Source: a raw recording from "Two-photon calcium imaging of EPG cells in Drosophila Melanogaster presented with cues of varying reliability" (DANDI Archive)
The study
The authors image EPG neurons, the head-direction (compass) cells of the Drosophila central complex, in head-fixed flies walking on an air-supported ball. They ask how cue reliability shapes the head-direction signal, and how cues are combined and learned.

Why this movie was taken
It is one of many recordings with different cues, not picked for what it shows. Here a bright stripe rotates around an adult female (fly 30, 60D05/GCaMP7f) in open loop, regardless of her turns; its speed, direction and position are not in the file. EPG axons tile the protocerebral bridge, a row of glomeruli running across the frame; each half maps the full circle of directions. GCaMP7f brightens with calcium. Top: fluorescence, mean of 12 planes, so depth is lost. Bottom: rise above each pixel's 20th percentile, more smoothed; leftover brain movement also shows. The clip lasts 29.88 s (138 frames, about 0.22 s apart, two volumes averaged each). In-plane motion was corrected, bleaching was not. No scale; the view is rotated 90 degrees and may be mirrored. Ball heading, sampled each second, goes from 0 to -323 degrees by 27 s, with reversals and a constant value at 6-9 s.

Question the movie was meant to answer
How does activity across the bridge behave over time while the stripe moves independently of the fly's turning?

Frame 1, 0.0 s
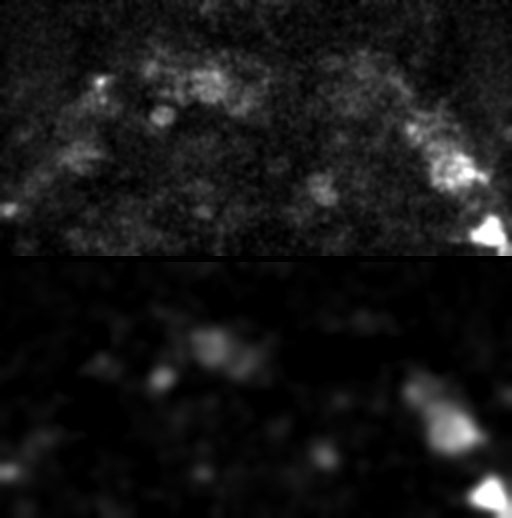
EPG neurons are the fly's compass cells. From other work, each has its dendrites in a wedge of the ellipsoid body and sends an axon to one glomerulus of the protocerebral bridge. Local excitation and broad inhibition, involving partners such as PEN and Delta7 neurons, sustain one bump of activity in the ring. PEN neurons shift it when the fly turns, while visual ring-neuron inhibition, through plastic synapses, anchors it to landmarks. Because each half of the bridge carries a full map, one heading should appear as two bumps, about one half-bridge apart.

Rotating the stripe independently of the fly's steps pits vision against self-motion. The test is whether the bump follows the stripe, follows her turning, or compromises between them.

At the start the compass holds an apparently single heading: GCaMP7f reports raised calcium in glomeruli near the midline in one half and toward the lateral end of the other, the expected matched pair. The lateral bump is stronger, while most other glomeruli are dim, as inhibition would predict. The very bright patch beyond that lateral end and the round spots below the bridge are probably EPG cell bodies or neurites, so I would not count them as bumps. One frame cannot say which cue sets this heading.

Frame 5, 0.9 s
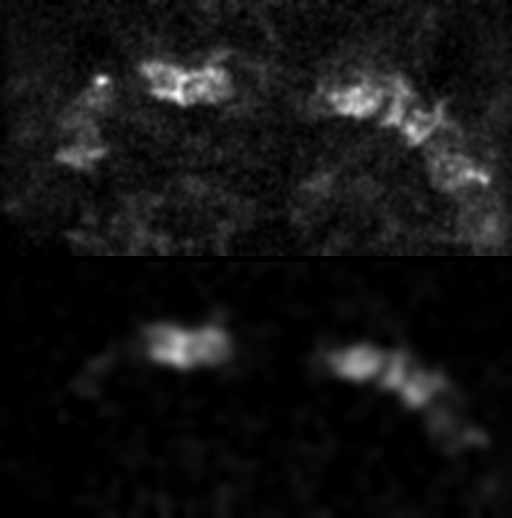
The compass is updating its heading: both bumps move along the bridge in the same direction, toward the midline in one half and laterally in the other. This is how two copies of one circular map should shift. In the first half, GCaMP7f signal fades in the lateral glomeruli while the next ones hold and more medial ones brighten, mostly after 0.4 s. In the other half, the near-midline flank dims and the lateral flank strengthens, a smaller shift.

Two drives could do this. PEN neurons could excite the leading side, or moving visual input could release it: from other work, visual ring neurons are GABAergic and steer the bump by disinhibiting some EPG neurons (PMC12724720). Either way, broad inhibition probably helps silence the trailing side. The stretched bump in the first half may partly be slow calcium and indicator decay behind a moving peak. Without stripe position, and with heading sampled only each second, the driver remains open.

The patch and spots outside the bridge vanished by 0.2 s while the bumps persisted, so the first frame probably sampled a different depth, and its bump strengths deserve less weight.

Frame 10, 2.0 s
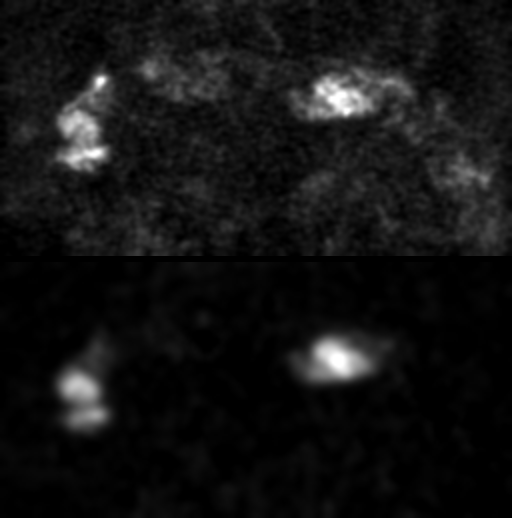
The compass sweeps on around its map and then slows. Both bumps continue in the direction already set. In one half, EPG activity passes from the middle glomeruli to those at the lateral end. In the other it loses its lateral tail and gathers nearer the midline, with a smaller peak shift. Old and new glomeruli are active together around 1.3 s, and by 1.7 s the handoff is nearly complete. The bump then creeps rather than stops: by 2.0 s the outermost glomerulus has brightened by almost half again, while the near-midline bump starts to fall.

The tail's steady fading supports the earlier idea that it was residual calcium behind the peak. The tighter, stronger bumps are probably local excitation concentrating activity while broad inhibition suppresses the old location, though glomeruli may also differ in GCaMP7f level. In the half with no dim gap, the glomeruli brighten in order, which favours a fast sweep over a jump, although indicator kinetics and volume averaging blur both. Matched movement in both halves argues for a real heading update, but stripe or turning could drive it.

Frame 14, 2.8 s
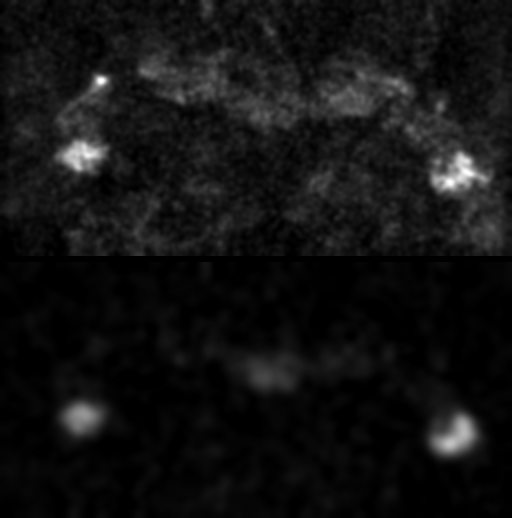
The compass heading moves on to the seam of its map. In one half, EPG activity shifts from the second-outermost glomerulus to the outermost by 2.4 s. In the other, the near-midline bump fades while the opposite lateral end lights up, joined by weaker activity at the midline by 2.8 s. Three active sites need not mean several headings: each half maps a full circle, so a bump leaving one end re-enters at the other. This fits continued movement in the same direction, almost back to the starting heading.

The handoff is not perfectly clean. At 2.4–2.6 s the bump in the second half weakens, and low GCaMP7f signal spreads across much of the bridge before regathering. The off-path signal sits in the middle glomeruli of both halves, at matching points of the map, while tissue outside the bridge does not brighten. That favours a real, brief broadening of the bump over depth movement. Inhibition may have loosened during the crossing, or old and new headings may have overlapped within one averaged volume. Stripe or turning could still be driving the movement.

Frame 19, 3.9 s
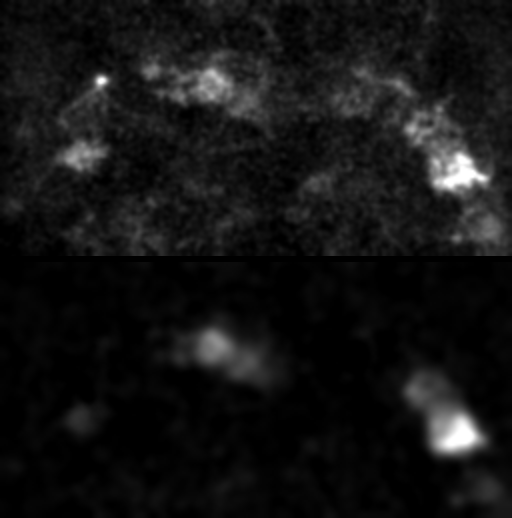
The compass crosses the seam of its map and starts another lap in the same direction. In the half where activity had split between the lateral end and the midline, the lateral-end glomerulus fades to near baseline by 3.5 s. The bump that re-entered at the midline moves outward and reaches the middle glomeruli from 3.7 s. In the other half, EPG activity fills the outermost glomerulus by 3.3–3.5 s and then recruits its medial neighbour. Outward from the midline in one half and inward from the lateral end in the other is a single direction on the circular map, the same one followed since the start. By 3.9 s the pattern is again that of the first moments, so one full turn of the heading took a little under 4 s.

The outermost glomerulus stays the strongest site as its neighbour joins in, perhaps because it holds more GCaMP7f or residual calcium. The diffuse activity has thinned, so broad inhibition has probably restored a single, if wide, bump.

The ball heading turns back between 3 and 4 s, from -122 to -96 degrees, yet the bump does not turn back with it. This is a first hint that something other than self-motion, probably the stripe, sets its direction.

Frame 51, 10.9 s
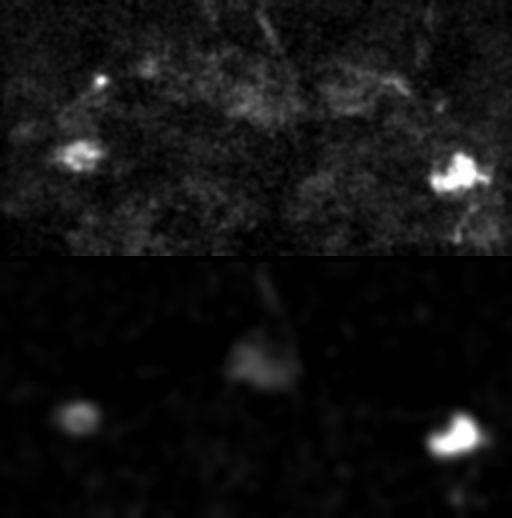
The compass keeps carrying its heading around the circle, nearly two laps since 3.9 s at just under 4 s each, roughly 92° per second. In the second lap, from 7.0 s, EPG activity in one half moves from near the midline through the middle glomeruli to the lateral end by 10.0 s. In the other half it moves from the lateral end to the midline, then reappears at the lateral end. By 10.9 s the seam pattern has returned.

This favours vision. The bump sweeps on at about its usual speed from 7 to 9 s while sampled ball heading is constant, and its pace far exceeds her average turning. Probably, the rotating stripe shifts ring-neuron inhibition and drags the bump along, although the constant value could be a tracking gap and stripe position is unavailable.

The bump also weakens, by roughly a quarter, from about 6 to 9 s, and recovers by 10 s. The loss appears at successive positions along the bridge, so it is not just one glomerulus with little GCaMP7f. Its overlap with the constant ball heading suggests that a fly turning less has a weaker bump; from other work, EPG bump amplitude varies with turning speed (PMC5440168). So visual drive may set where the bump goes while her movement adjusts its gain.

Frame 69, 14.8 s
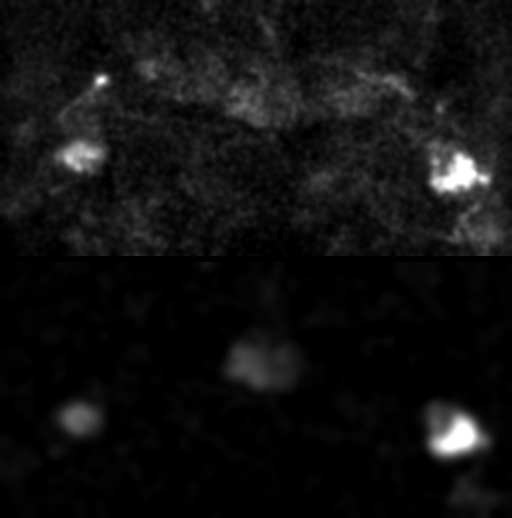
The compass repeats the same lap in the same direction in just under 4 s, ending back at the seam, so the rotation is a sustained state. Both halves carry the bump in register: as EPG activity runs outward from the midline in one, it runs from the lateral end inward in the other, then re-enters laterally.

Over this lap the ball swings back and forth but ends almost where it began, at -197 degrees at 11 s and -198 at 15 s. The heading signal has gone once around with almost no net turn, which strengthens the case that the stripe drives the bump; probably moving ring-neuron inhibition overrides conflicting self-motion. Stripe position is still needed to prove it.

Within the lap, progress looks uneven. Activity lingers at the lateral end, then around 12.2 s stretches across several glomeruli and reaches near the midline by 12.9 s. Weaker visual drive over part of the circle, or uneven glomerular GCaMP7f, could explain this.

The near-midline bump dims again near the seam at 14.2 s, so this dimming probably belongs to the position on the map. The wide spread of signal seen at 2.4–2.6 s does not return here, so that was something less regular.

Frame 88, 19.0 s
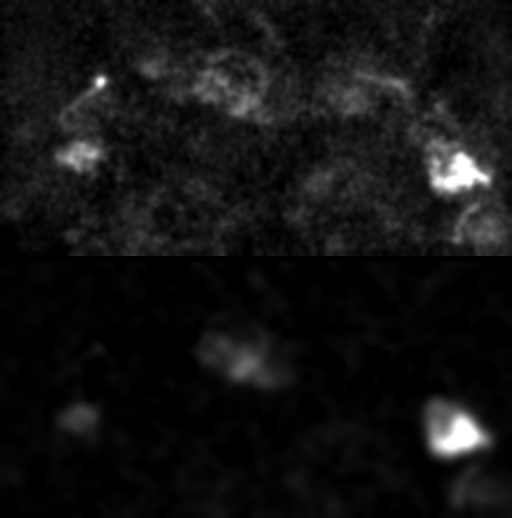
The compass stays locked in the same rotation, completing another lap in the same direction in about 4 s. The seam pattern returns slightly past its 14.8 s phase: the fading half has a dimmer lateral end, and the midline bump has moved further outward. Both halves stay in register, without clear loss of bump strength. The heading has now circled more than four times. Her turning is not random against this: the ball tends to turn one way in one part of each lap and partly back in another. She is probably reacting to the stripe each time it passes, so a shared rhythm alone cannot separate vision from self-motion. Direction and size can: the bump never turns back when she does, and over this lap the ball nets only about -38 degrees. That still fits stripe control.

The unevenness also repeats. In the other half, EPG activity lingers laterally until 15.5 s, stretches across several glomeruli at 16.1 s, and gathers near the midline by 17.0 s, each about one lap after the earlier event. Probably, direction-dependent drive or a repeating stripe speed profile sets this timing.

Brightness seems partly glomerular: at 18.3 s midline signal is faint while both lateral ends remain bright. Uneven GCaMP7f or arbor density, rather than a weakened heading, probably explains this dimming.

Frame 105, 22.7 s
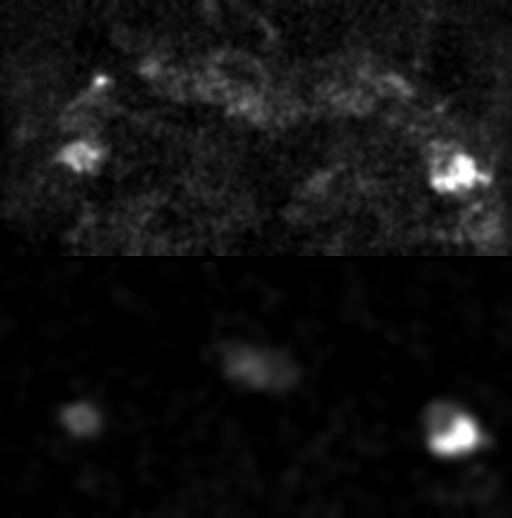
The compass completes another lap in the same direction and returns to the seam of its map, but this lap is less smooth. By 20.3–20.7 s the bump runs about 0.4 s late, roughly 35° behind the previous lap. At 20.9 s both halves step ahead together and recover most of the lost phase within about 0.2 s: middle glomeruli fade in one half as its lateral end rises, and in the other the activity stretched over several glomeruli gathers near the midline. Because both copies step at once, this is a real catch-up of the heading rather than an effect of the dim gap between glomeruli in one half. A steady external drive would produce such a correction, pulling a lagging bump back to the stripe. The ball had turned back from -278 to -217 degrees between 18 and 20 s, so self-motion may have held the bump back, but one event cannot show that.

After the step the bump is weaker: near the midline it peaks about a third lower than on the previous lap, and it rebuilds only toward 22.7 s. The lap still takes a little over 3.7 s: the 22.7 s phase is slightly earlier than at 19.0 s. Her ball turns net only about 12° per second over the clip. The midline is faint again at 22.0 s, as at 18.3 s, which supports a position-dependent cause for that part of the dimming.

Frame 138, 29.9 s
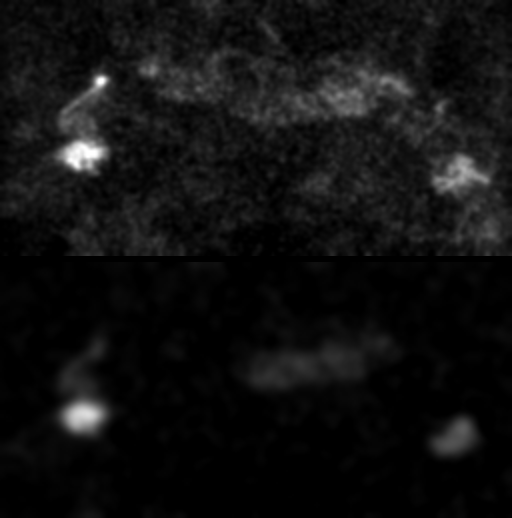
The compass keeps rotating in the same direction to the end, adding nearly two more laps at full strength. Activity at 29.9 s best matches the patterns at 26.0–26.2 s, so a lap still takes about 3.7 to 3.9 s. The bump has now gone around more than seven and a half times, while the ball turned less than one revolution net by 27 s. Her turns also reversed repeatedly without reversing the bump. That mismatch fits stripe-driven ring-neuron inhibition outweighing self-motion, though stripe position is still needed to prove it.

In one half EPG activity lingers at the lateral end until about 27.5 s, reaches the glomeruli nearer the midline by 28.4 s, then stays there until about 29.4 s. At 27.9 s the bump is compact in one half yet strung over several glomeruli in the other. Since both copies carry one heading, bump width probably depends partly on local arbor density and GCaMP7f level. At 28.4 s faint activity bridges the dim gap in the half where the bump runs to the lateral end, so here the heading sweeps through the gap rather than leaping it.

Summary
EPG neurons hold the fly's heading as one bump in the ellipsoid body, and their axons copy it into both halves of the bridge (PMC9477501). From other work, recurrent excitation and broad inhibition sustain the bump, while PEN (self-motion) and ring-neuron (visual, GABAergic) inputs move it.

Here the compass circles in one direction from the first frames to the last. As activity runs outward from the midline in one half, it runs inward from the lateral end in the other, then re-enters at the opposite end. One outermost glomerulus fills near 0.3, 3.6, 7.2, 11.5, 15.2, 19.1, 23.0 and 26.9 s; its counterpart in the other half peaks every 3.9 s from 2.4 to 26.0 s. The lap lasts 3.9 s, about 92° per second. The three active sites at each seam are one heading leaving one end of the map and re-entering at the other.

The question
The bump does not stay fixed or follow the measured ball turning. It makes over seven and a half laps in register across both halves, while the ball turns less than one revolution net. Her turning does share the rhythm: the ball turns mainly one way in part of each lap and partly back in the rest, so she probably reacts to the stripe as it passes. But the bump never turns back when she does, and it sweeps on from 7 to 9 s at constant ball heading, though that could be a tracking gap.

A second open-loop recording of this fly shows the same direction, a 3.9 s lap and nearly the same starting phase. In a closed-loop recording of this fly the rhythm is absent. A repeating stimulus path with a stable bump offset would explain this. It is not universal: in another fly one recording shows a partial rhythm of about 3.8 s without clear laps, and another shows little.

The movie answers how activity behaves clearly, but why only partly. Stripe control is the best explanation, yet without stripe position I cannot measure its gain, offset or lag, or exclude a small self-motion contribution.

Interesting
1. The bump moves unevenly. The outermost glomerulus stays above half-maximum for 1.5–2 s of most laps, longer than a bump about 100° wide (PMC5440168) would need at this speed, with faint early flickers near 6.3 and 13.7 s. Visual drive may vary with direction, GCaMP7f and arbors may be uneven, and indicator decay lengthens the dwell. At 20.7 s the bump runs about 35° late, then catches up in about 0.2 s. Confidence is moderate for the pattern, low for its cause. Test: align phase to stripe position, reverse the stripe, and normalise to a structural marker.

2. The whole bump is about a quarter weaker from 6 to 9 s, during the constant ball reading, yet keeps its speed. Standing still might lower EPG gain without stopping visual steering; other work links bump amplitude to turning speed (PMC5440168). But the bump also weakens near 21 s while she turns. Confidence is low to moderate. Test: relate bump amplitude to walking speed across laps and flies.

3. A thin process and patch beyond that glomerulus brighten with each of its pulses but about 0.4 s later, in both open-loop recordings of this fly. Scattered light would show no delay. They may be neurites or cell bodies of EPG neurons with slower calcium, or of neurons tuned slightly further along the lap. Confidence is moderate for the delay, low for identity. Test: image single planes with sparse labelling.

